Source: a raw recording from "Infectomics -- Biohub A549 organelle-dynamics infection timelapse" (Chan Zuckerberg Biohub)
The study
Live A549 human lung adenocarcinoma cells carrying a fluorescent reporter are filmed on Mantis, a combined label-free and light-sheet microscope. With this marker, the archive holds uninfected fields (wells B1, B3) and fields infected with dengue virus at MOI 5 (wells B2, C2), collected to follow organelle dynamics during infection.

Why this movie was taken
It is one uninfected control field; no virus or vehicle was added. Top panel: fluorescence, green = G3BP1 (cytosolic; gathers in stress granules), magenta = mCherry sensor that reports viral infection. From general knowledge, not the record, such sensors sit on the endoplasmic reticulum and move into the nucleus when cut by the viral protease. Bottom panel: label-free phase of the same field, one plane. 125 frames, 10 min apart, from 4.5 h to 25.17 h after the plate's other wells were infected; 0.177 µm per pixel. Fluorescence is a projection that may not span the cells' whole depth, shown with gamma 0.7 and fixed contrast; the brightest parts can saturate. Bleaching, drift and focus are not corrected. Fields of one well may overlap. The field was not chosen for what it shows and may be uneventful.

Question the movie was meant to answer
Without virus, how do G3BP1, the sensor and the cells' shape and behaviour look over about 20 h, for comparison with infected wells?

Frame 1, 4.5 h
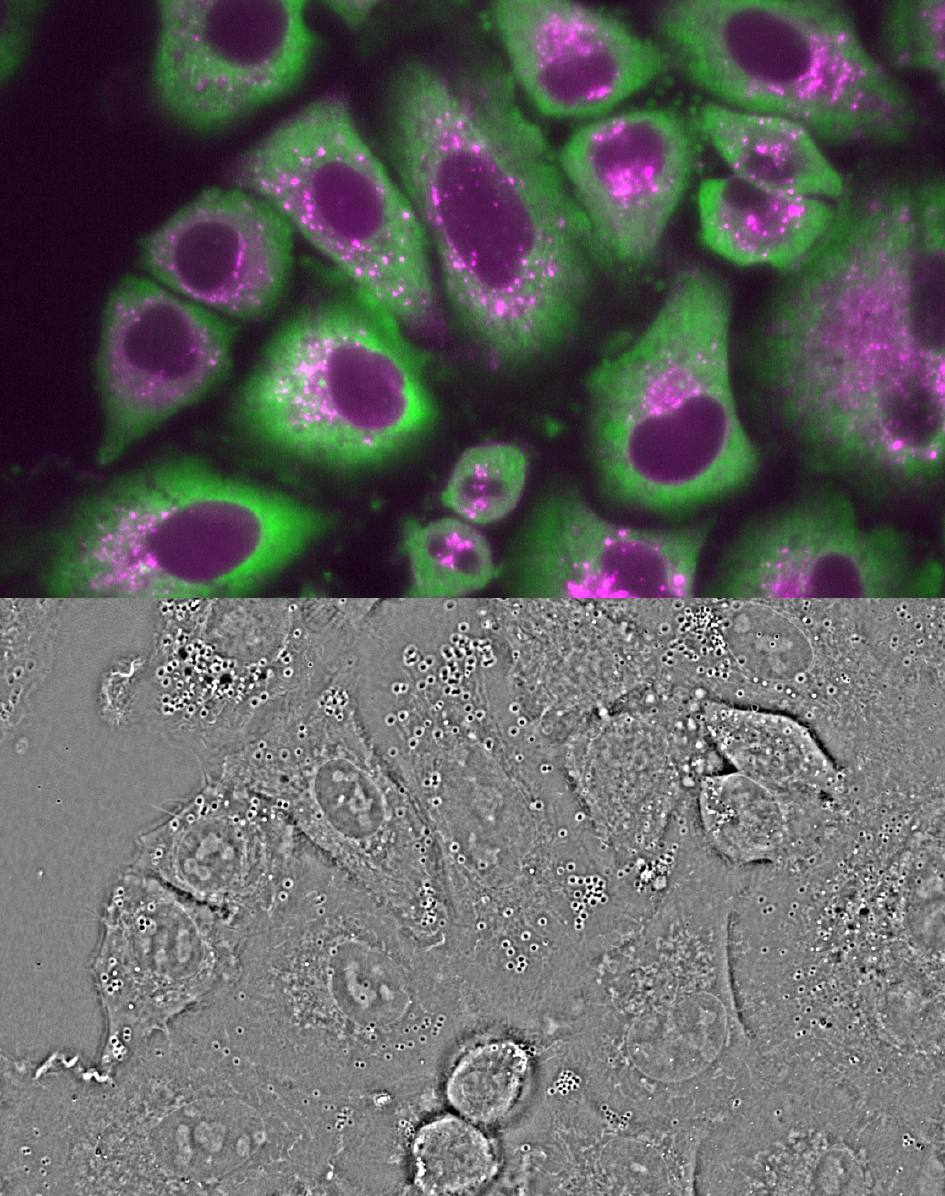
These are A549 cells, a human lung adenocarcinoma line with alveolar type II-like traits, growing as a loose epithelial sheet with open substrate at one edge. G3BP1 is an RNA-binding protein. In other work, when stress stalls translation and releases mRNA from ribosomes, it condenses with that RNA into stress granules, a response that dengue is reported to suppress. The sensor should stay on ER membranes until viral protease frees its mCherry to enter the nucleus. With no virus here, the field tests how both reporters behave through ordinary growth, division and crowding.

The cells now look unstressed: G3BP1 is diffuse through the cytoplasm and excluded from nuclei, with no clear granules. The sensor forms bright puncta, often clustered beside the nucleus and, in one cell, nestled in its indentation, where the centrosome and Golgi usually lie. These are probably lysosomes or autophagic bodies, where mCherry resists degradation, rather than a viral signal. Nuclei also carry a faint, even sensor signal, a baseline that infected cells must exceed.

Phase shows spread cells with intact nucleoli and many refractile droplets, probably lipid. Two small, rounded neighbours are probably daughters of a recent division, and the compact pair farther up may be slightly older sisters, so the population seems to be cycling.

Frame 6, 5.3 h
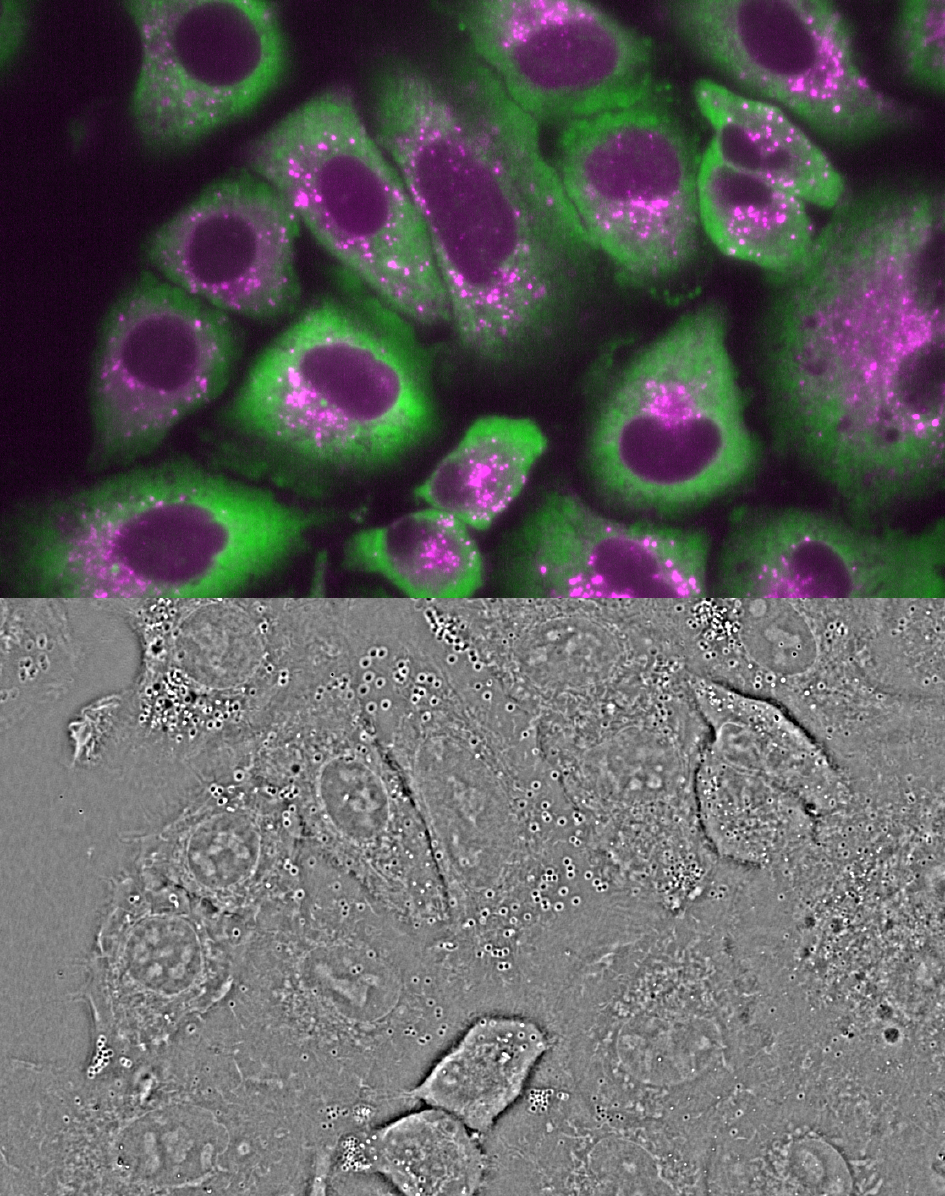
The two small neighbours are re-adhering and spreading, which strengthens the reading that they are daughters of a recent division. They change from rounded to angular within about 20 minutes, then extend pointed edges, and their phase outlines flatten. Their sensor puncta gather into a cluster over or beside each nucleus. In other cells, Rac-driven actin and new adhesions power such spreading, while dynein carries lysosomes toward the centrosome, so the same may be happening here.

The two neighbours at the top of the sheet also flatten, and their nuclei look broader with clearer nucleoli. In the lower of the two, puncta shift from overlying the nucleus to a crescent beside it. The compact pair next to them stays compact, so spreading is not synchronous. The indented nucleus reorients, with its puncta still nested in the notch.

G3BP1 remains diffuse. Small G3BP1 dots around cell edges lie outside the cell bodies, so they are probably protrusion tips or membrane remnants rather than stress granules. No nucleus clearly gains sensor.

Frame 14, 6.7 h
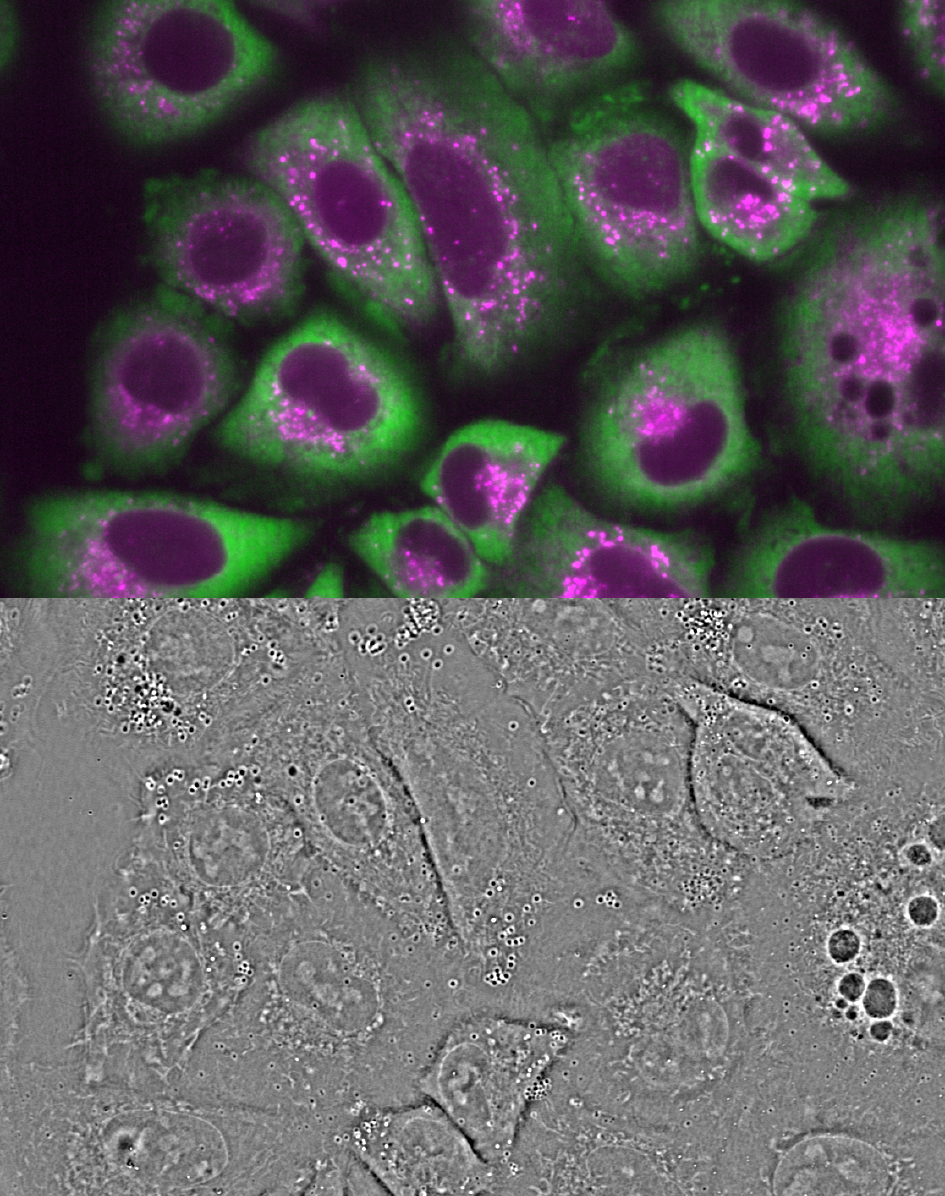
The very large cell at the sheet's right is building big, fluid-looking vacuoles. Tiny vesicles at 5.3 h enlarge steadily, and by 6.7 h a few round compartments several micrometres wide replace the cluster of smaller ones. That pattern suggests fusion plus water influx, though no single fusion is resolved. The vacuoles exclude both G3BP1 and the sensor and have sharp phase borders, so they are probably swollen endosomes, lysosomes or macropinosomes. Lipid droplets would rarely grow this fast. Because the cell is uninfected, vacuolation alone cannot be read as a dengue effect.

The upper of the two recent daughters keeps spreading: its flank becomes pointed and its nucleus clears as puncta settle beside it. In the cell with the notched nucleus, puncta stay packed in the notch as the nucleus turns. A neighbour's nucleus also becomes bean-shaped, with puncta along its concave side, probably around the centrosome.

G3BP1 forms no convincing stress granules, even in the vacuolating cell, and no nucleus clearly gains sensor.

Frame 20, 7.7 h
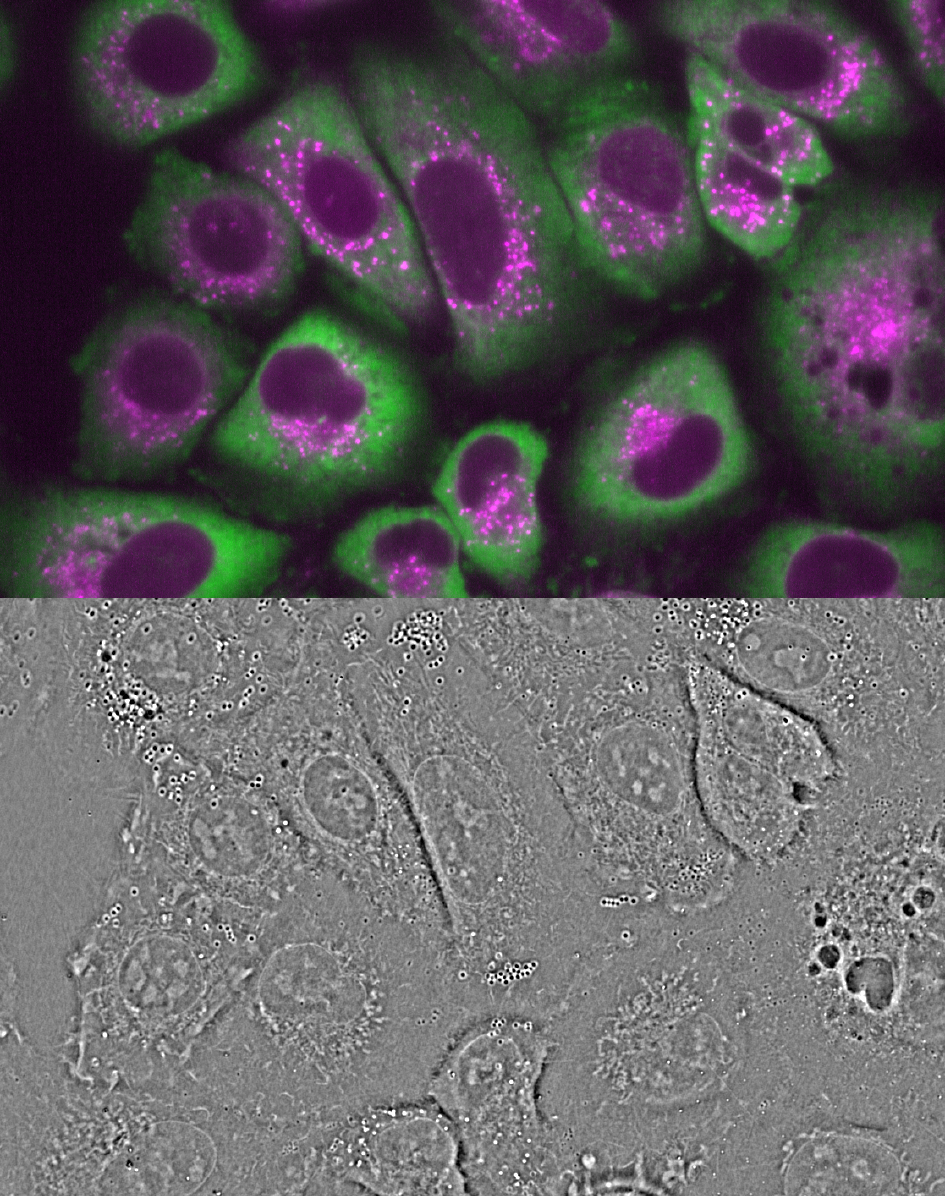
The large cell's vacuoles are now remodelling rather than simply swelling. Their total area in phase peaks near 7.0 h and falls by about a third by 7.7 h. They stay mostly round and tense until about 7.2 h, break into a larger number of smaller, irregular compartments by 7.5 h, and by 7.7 h one lobed compartment has re-formed beside several small ones. This suggests fission, fusion and some deflation together, as in maturing macropinosomes or endolysosomes that fuse, divide and export water and ions, though a shift in depth could hide some. G3BP1 stays diffuse, so the vacuolation still comes without visible stress granules.

Beside the recent daughters, a cell with bright sensor puncta withdraws from the field late in the interval, leaving a strongly refractile, fibre-fringed edge. It is probably retracting or rounding, perhaps for mitosis, but its nucleus is out of view. The upper daughter pulls in its pointed flank between 7.3 and 7.7 h, so its spreading is not one-way. The lower daughter's nucleus indents around its puncta, like its neighbours' nuclei. No nucleus clearly gains sensor.

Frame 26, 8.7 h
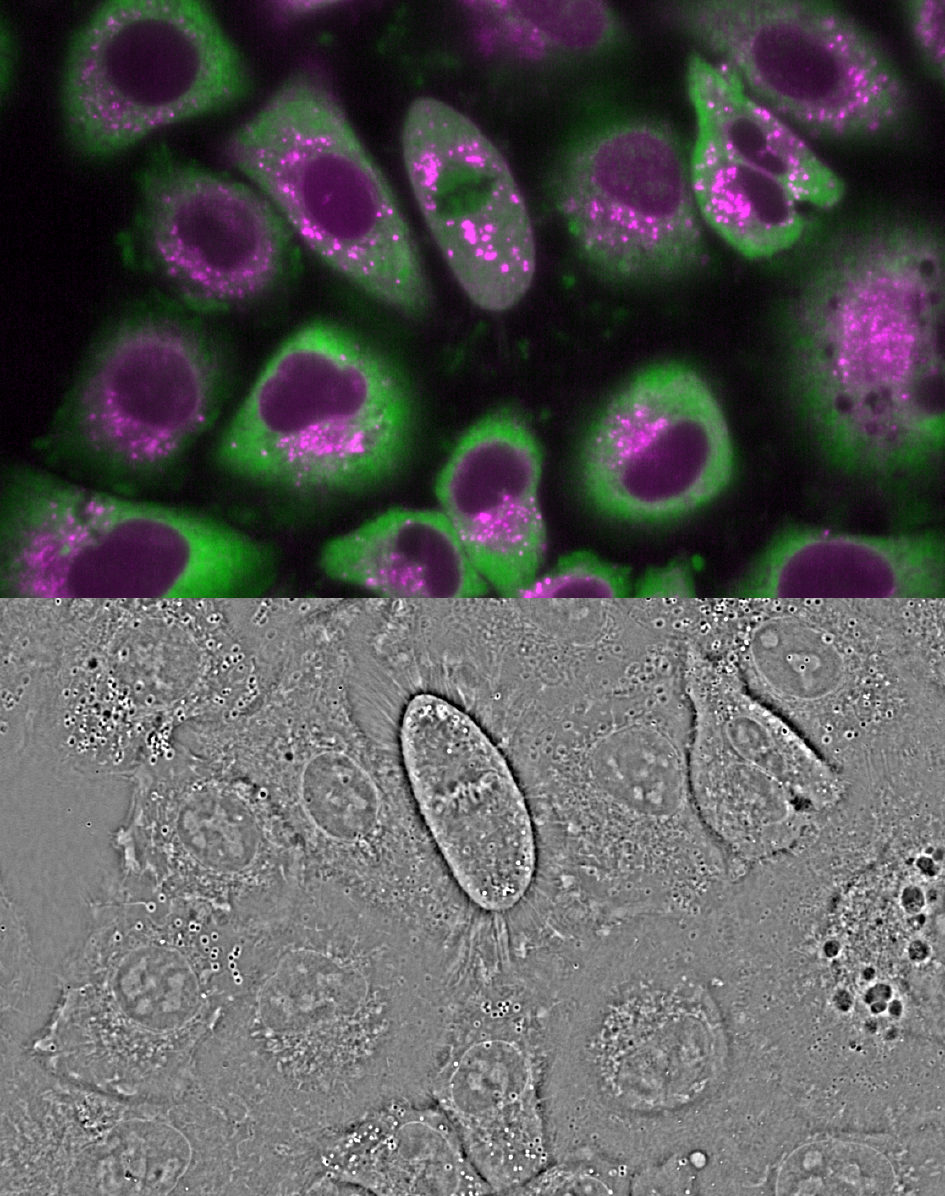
The long central cell enters mitosis and reaches a metaphase-like stage in about 20 minutes. Its nucleus is intact at 8.3 h; by 8.5 h the diffuse nuclear sensor signal has dispersed and G3BP1 enters the former nuclear space, so the envelope has broken down. By 8.7 h phase shows a band of chromosomes across the cell, which has rounded into a tense ellipse tethered by retraction fibres, probably through cortical actomyosin and adhesion loss. Sensor puncta look coarser and lie on both sides of the plate, probably kept out by the spindle. Mitosis thus redistributes the sensor without virus, and G3BP1 forms no clear granules.

The cell that withdrew earlier blebs at the field's lower edge at 8.2–8.5 h, then looks smoother by 8.7 h. That favours division and re-spreading over death, though its chromosomes stay out of view.

The vacuolated cell's lobed compartment gives way to smaller round ones, so remodelling continues.

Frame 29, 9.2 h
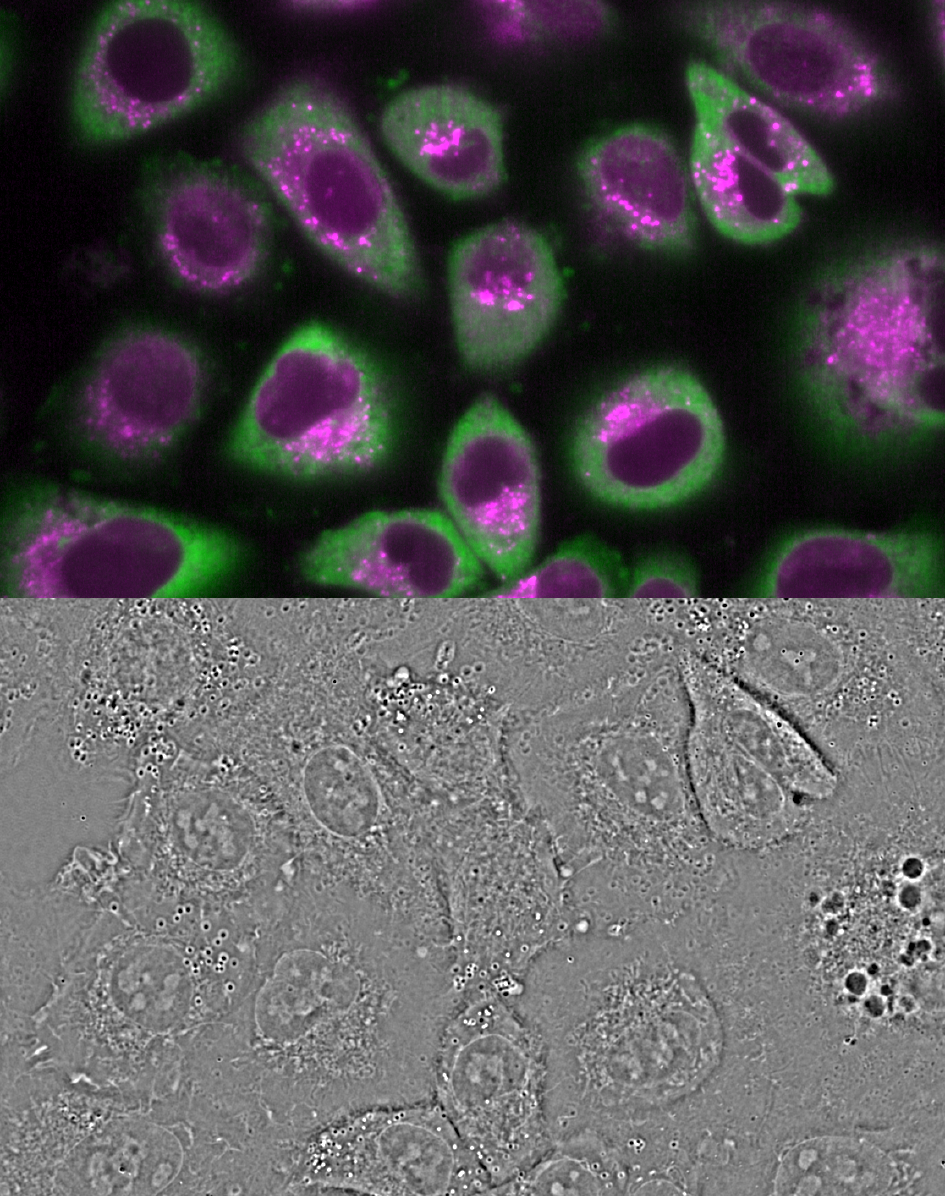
The mitotic cell completes chromosome segregation and divides into two spreading daughters within about 20 minutes. The metaphase-like plate persists at 8.8 h while the cell shortens and rounds. By 9.0 h two chromosome masses flank a narrow waist, so anaphase and actomyosin furrowing both occurred within that 10-minute gap. Sensor puncta are shared between the halves and line the waist, while the midzone keeps G3BP1 but little sensor, probably because central-spindle microtubules exclude membranes.

By 9.2 h both daughters are flattening against the substrate. The upper nucleus already excludes G3BP1 and holds diffuse sensor, so its envelope has probably resealed and import resumed. Sensor puncta gather beside it, but still overlie the lower nucleus. This nuclear return restores a baseline without viral cleavage. G3BP1 forms no clear granules.

At the lower edge, two adjacent cells now each show a nucleus, supporting division of the cell that blebbed earlier. The upper of the earlier daughters points a tip toward the vacated space.

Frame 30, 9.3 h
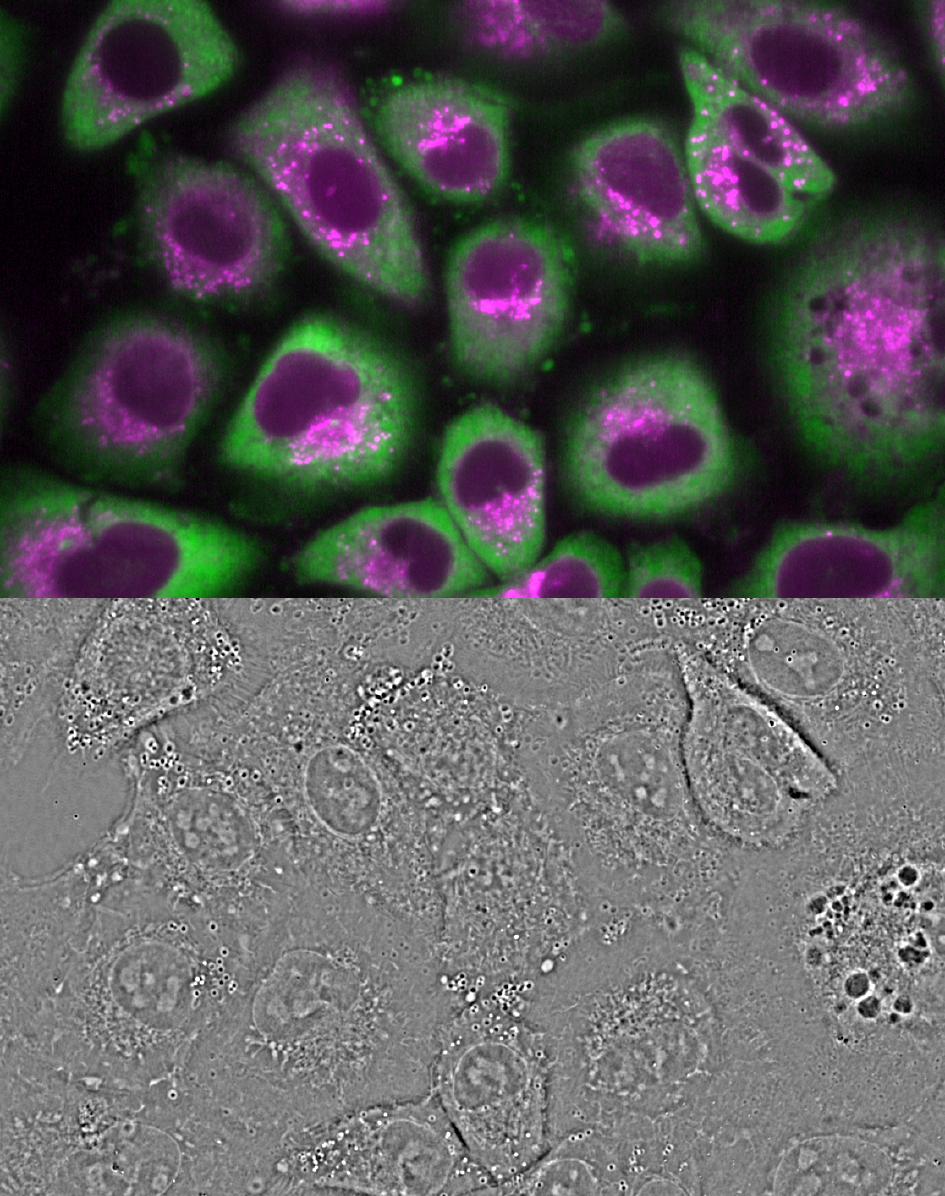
The lower new daughter now completes the nuclear recovery its sister showed 10 minutes ago. Its nucleus becomes rounder and more sharply outlined, excluding G3BP1 while holding even sensor, so its envelope has probably resealed and import resumed. Its sensor puncta no longer mostly overlie the nucleus but pack into a band along its lower side. The upper daughter's puncta lie above its nucleus, so the two clusters mirror each other on the sides facing away from the sister. That fits lysosome-like bodies gathering by dynein around centrosomes still near the old spindle poles. Both cells keep flattening.

The cell at the sheet's upper left retracts beside the open substrate: its edge turns angular and refractile, fibres trail from one flank, and its droplets crowd together. Its nucleus still excludes G3BP1, but phase shows a coarse interior without clear nucleoli, which fits condensing chromosomes. It may therefore be starting to round for mitosis, although simple retraction is not excluded.

G3BP1 looks broader in many cells at once, including the vacuolated one, which suggests a depth shift rather than synchronous spreading. No clear granules form.

